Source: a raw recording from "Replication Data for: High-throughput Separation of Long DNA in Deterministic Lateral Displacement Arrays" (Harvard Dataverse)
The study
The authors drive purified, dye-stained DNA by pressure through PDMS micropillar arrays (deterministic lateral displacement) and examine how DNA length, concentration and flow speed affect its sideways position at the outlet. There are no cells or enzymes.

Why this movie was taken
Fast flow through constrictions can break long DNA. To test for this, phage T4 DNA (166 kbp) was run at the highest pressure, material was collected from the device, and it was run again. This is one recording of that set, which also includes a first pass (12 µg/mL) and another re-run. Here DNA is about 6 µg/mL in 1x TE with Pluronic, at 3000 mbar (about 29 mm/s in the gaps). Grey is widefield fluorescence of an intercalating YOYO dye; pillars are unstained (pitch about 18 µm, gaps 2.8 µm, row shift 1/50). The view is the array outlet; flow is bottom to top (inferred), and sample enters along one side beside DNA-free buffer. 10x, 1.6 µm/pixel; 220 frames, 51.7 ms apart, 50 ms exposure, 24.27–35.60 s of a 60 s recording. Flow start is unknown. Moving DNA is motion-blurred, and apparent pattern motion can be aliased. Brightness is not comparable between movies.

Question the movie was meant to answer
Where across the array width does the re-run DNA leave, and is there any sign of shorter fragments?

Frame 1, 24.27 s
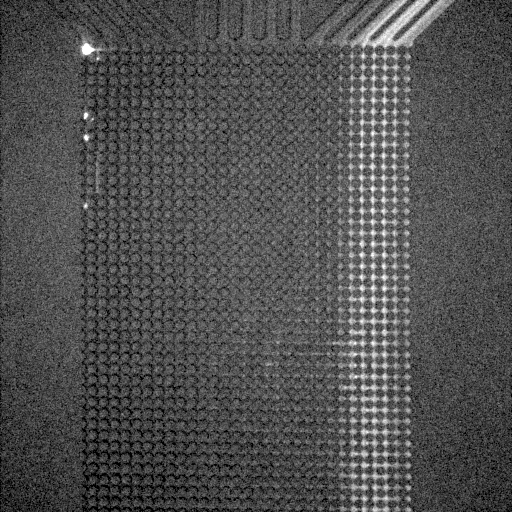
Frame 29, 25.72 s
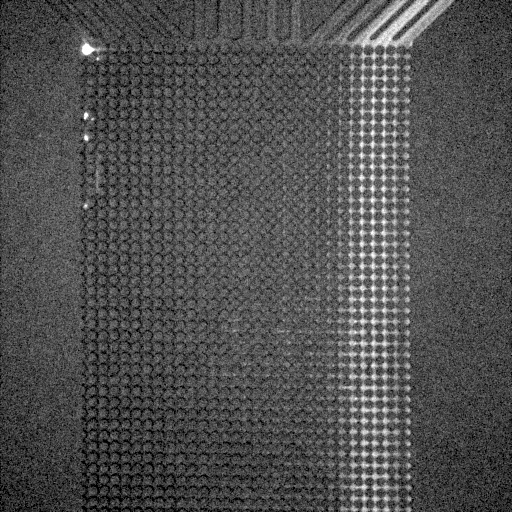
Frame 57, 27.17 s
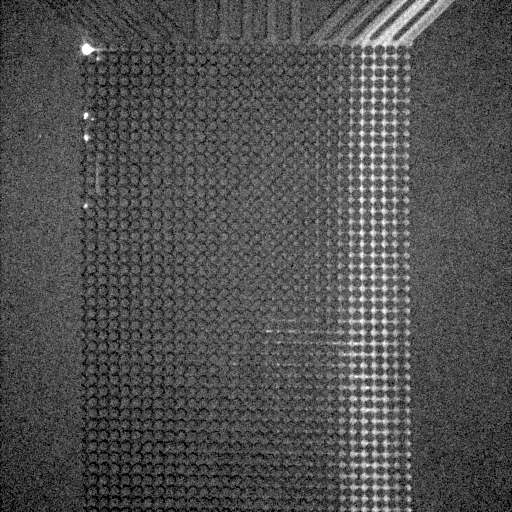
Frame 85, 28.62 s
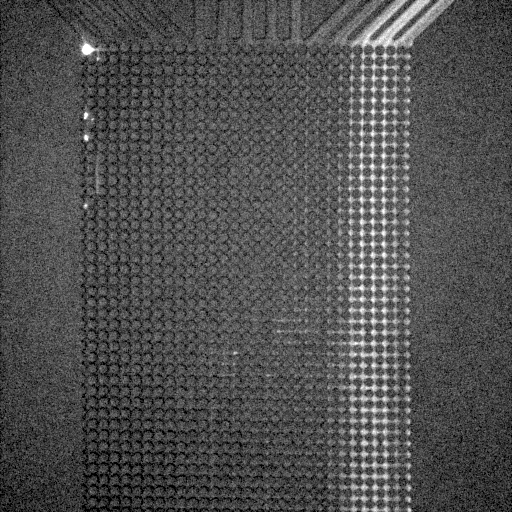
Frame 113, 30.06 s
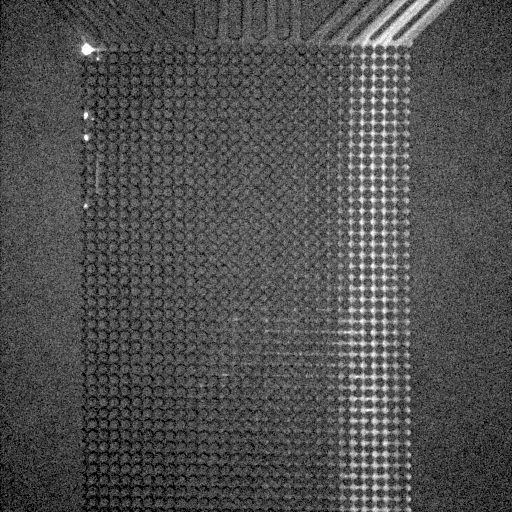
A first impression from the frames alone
A belt fixed in place where DNA strays sideways, with its contents redrawn at every exposure. Seen: throughout the recording, transverse streaks and spots extend from the stream over the same rows, often to about ten columns and sometimes to thirteen or fourteen. Rows nearer the outlet and farther upstream are much quieter. The pattern differs completely between consecutive exposures (33.48, 33.53 and 33.63 s), yet overall strength neither grows nor fades. Known: concentrated long DNA can form elastic waves or zig-zag patterns in pillar arrays. Inference: the fixed place suggests a geometric trigger or debris, and the random timing suggests elastic fluctuation of stretched T4 DNA. Such an elastic effect would be surprising at about 6 µg/mL, a dilute sample. It would also be a side leak that affects sorting and is not described in the background.

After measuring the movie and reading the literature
A belt where DNA flickers behind pillars
In one fixed belt of the pillar array, faint DNA keeps lighting up the slow pockets between one pillar and the next, in separate columns, so what looked like DNA straying sideways is many unconnected flickers.

What could not be tested comes first: no tracer beads, DNA-free flow, pressure series or brightfield were available, so the cause is open. The downstream hand-on described below was clear in only one of three movies.

Long DNA driven through a pillar array meets fast lanes between side-by-side pillars and slow pockets between one pillar and the next in the same column. The first reader saw transverse streaks in a fixed belt and read them as DNA straying sideways.

The belt is real. Bright outlier pixels are about 80 times commoner there than near the outlet and hold steady through the 11 s excerpt without drift. Discrete bright events number 147 against zero negative-going controls, mostly 14-29 rows before the outlet. Focus alone does not explain it: the stream is resolved at all heights, while belt variance rises and falls. Each pocket is bright only rarely, in at most 2.3% of frames.

The sideways reading fails. Removing the mean image leaves spots one pocket wide. Pocket variance is 3.3 to 5 times that over pillars, while lanes show no excess. Across 99 neighbouring-column pairs the correlation is nil; along columns it is positive, partly from column-long smear. The ten-column streaks are steady banding plus independent spots.

The pattern is almost, not wholly, redrawn. A bright pocket tends to be followed a frame later by the next pocket downstream (122 pairs, 0.076, about twelve shuffle standard deviations). The upstream value is negative, which I cannot explain, and two diagonal values are marginal. Neither other movie shows the signature distinctly. Slow hand-on is therefore an inference, and 50 ms exposures could alias it.

A pocket belt appears in 3 of 3 recordings, at rows 18-30, 11-25 and 3-12, so its place is fixed within an excerpt but not between recordings. Sideways correlation is near zero in the others too, except a weak positive value nearest the first-pass outlet. Its arch around the outlet channels hints at an end-effect; debris is not excluded.

The source already reports DNA blobs in low-velocity areas and stream instabilities, including in a run with T4 at 8 µg/mL. The nearest paper, PMC10893274, describes accumulation and shedding in the same pockets, same-column cascades and fixed fluctuating zones in concentrated DNA. What is left as new is a localized belt in an ordered array with dilute DNA. Elastic shedding and separate molecules hooking and slipping would look alike here. Whether the DNA is intact T4 is also unproven.

Verdict: a real, recurring new case of a known kind; the sideways leak is not supported. A short-exposure, high-magnification pressure and concentration series with tracer beads would decide the mechanism.

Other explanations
1. Sideways leak or elastic sideways excursions (first reader): about 8%. Against: 99 neighbour pairs at -0.005±0.007, no clear sideways lag, no excess lane variance, mean lane brightness 19.9, 19.5, 19.3, 17.3 at rows 18-28 without a step. For: weak positive sideways correlation in the first pass near its outlet.
2. Focus, astigmatism or illumination: about 8% as sole cause. For: pillar outlines and row banding also change upstream in DNA-free columns. Against: stream resolved everywhere, belt variance rises and falls, only wakes fluctuate.
3. Debris or pillar damage setting the position: about 15%; no object is seen in the belt and position differs between runs, but brightfield is needed.
4. Noise: <1% (147 positive against 0 negative events).
Within the favoured pocket explanation two mechanisms are undecided: separate long molecules hooking and slipping (about half; a five-pocket string in frame 5 fits one molecule), or collective elastic filling and shedding (about half).

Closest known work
Nearest: PMC10893274 (opened in passages). Concentrated lambda DNA (400 µg/mL, C/C* about 4): accumulation and shedding in vortices between pillars along the flow in quadratic arrays; same-column downstream shedding cascades without sideways coupling in a sparse array; fixed stable and fluctuating zones in a disordered array. Same: pockets, streamwise coupling, fixed zones. Left as new: a localized belt in an ordered DLD array near its outlet, with far more dilute T4 DNA.
PMC10603618 (opened in passages): triangular pillars, concentrated DNA; depleted zones, vortex accumulation, likened to 'dead-zone washing'; inlet-localized instabilities without sideways transport. Different geometry and concentration.
PMC9611613 (source, opened): blobs in low-velocity areas and stream instabilities; no belt.
Seen as abstracts only: PMC5827740 (viscoelastic DLD), PMC11506467 (DLD boundary effects); neither abstract mentions this.

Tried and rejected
Drift and repeated frames: none. Focus, illumination or display gamma as sole cause: rejected with stream and DNA-free columns, though they contribute to the steady row banding. Projection, averaging and excerpting: the widefield view sums over depth, so pocket filling and position in depth cannot be told apart; the 50 ms exposure hides all faster motion and could merge several passages into one spot or alias the lag; smoothing of 0.5 px and a fixed gamma cannot confine variance to wakes. The 11 s excerpt limits 'fixed' to those 11 s. Horizontal/vertical temporal filters were confounded by spot shape. The first lag test had a detrending bias and was repeated without temporal detrending and with shuffles. Rigid-lattice contrast in DNA-free columns was badly registered, and the block fit may misregister in the lowest main-movie rows; I do not rely on either.

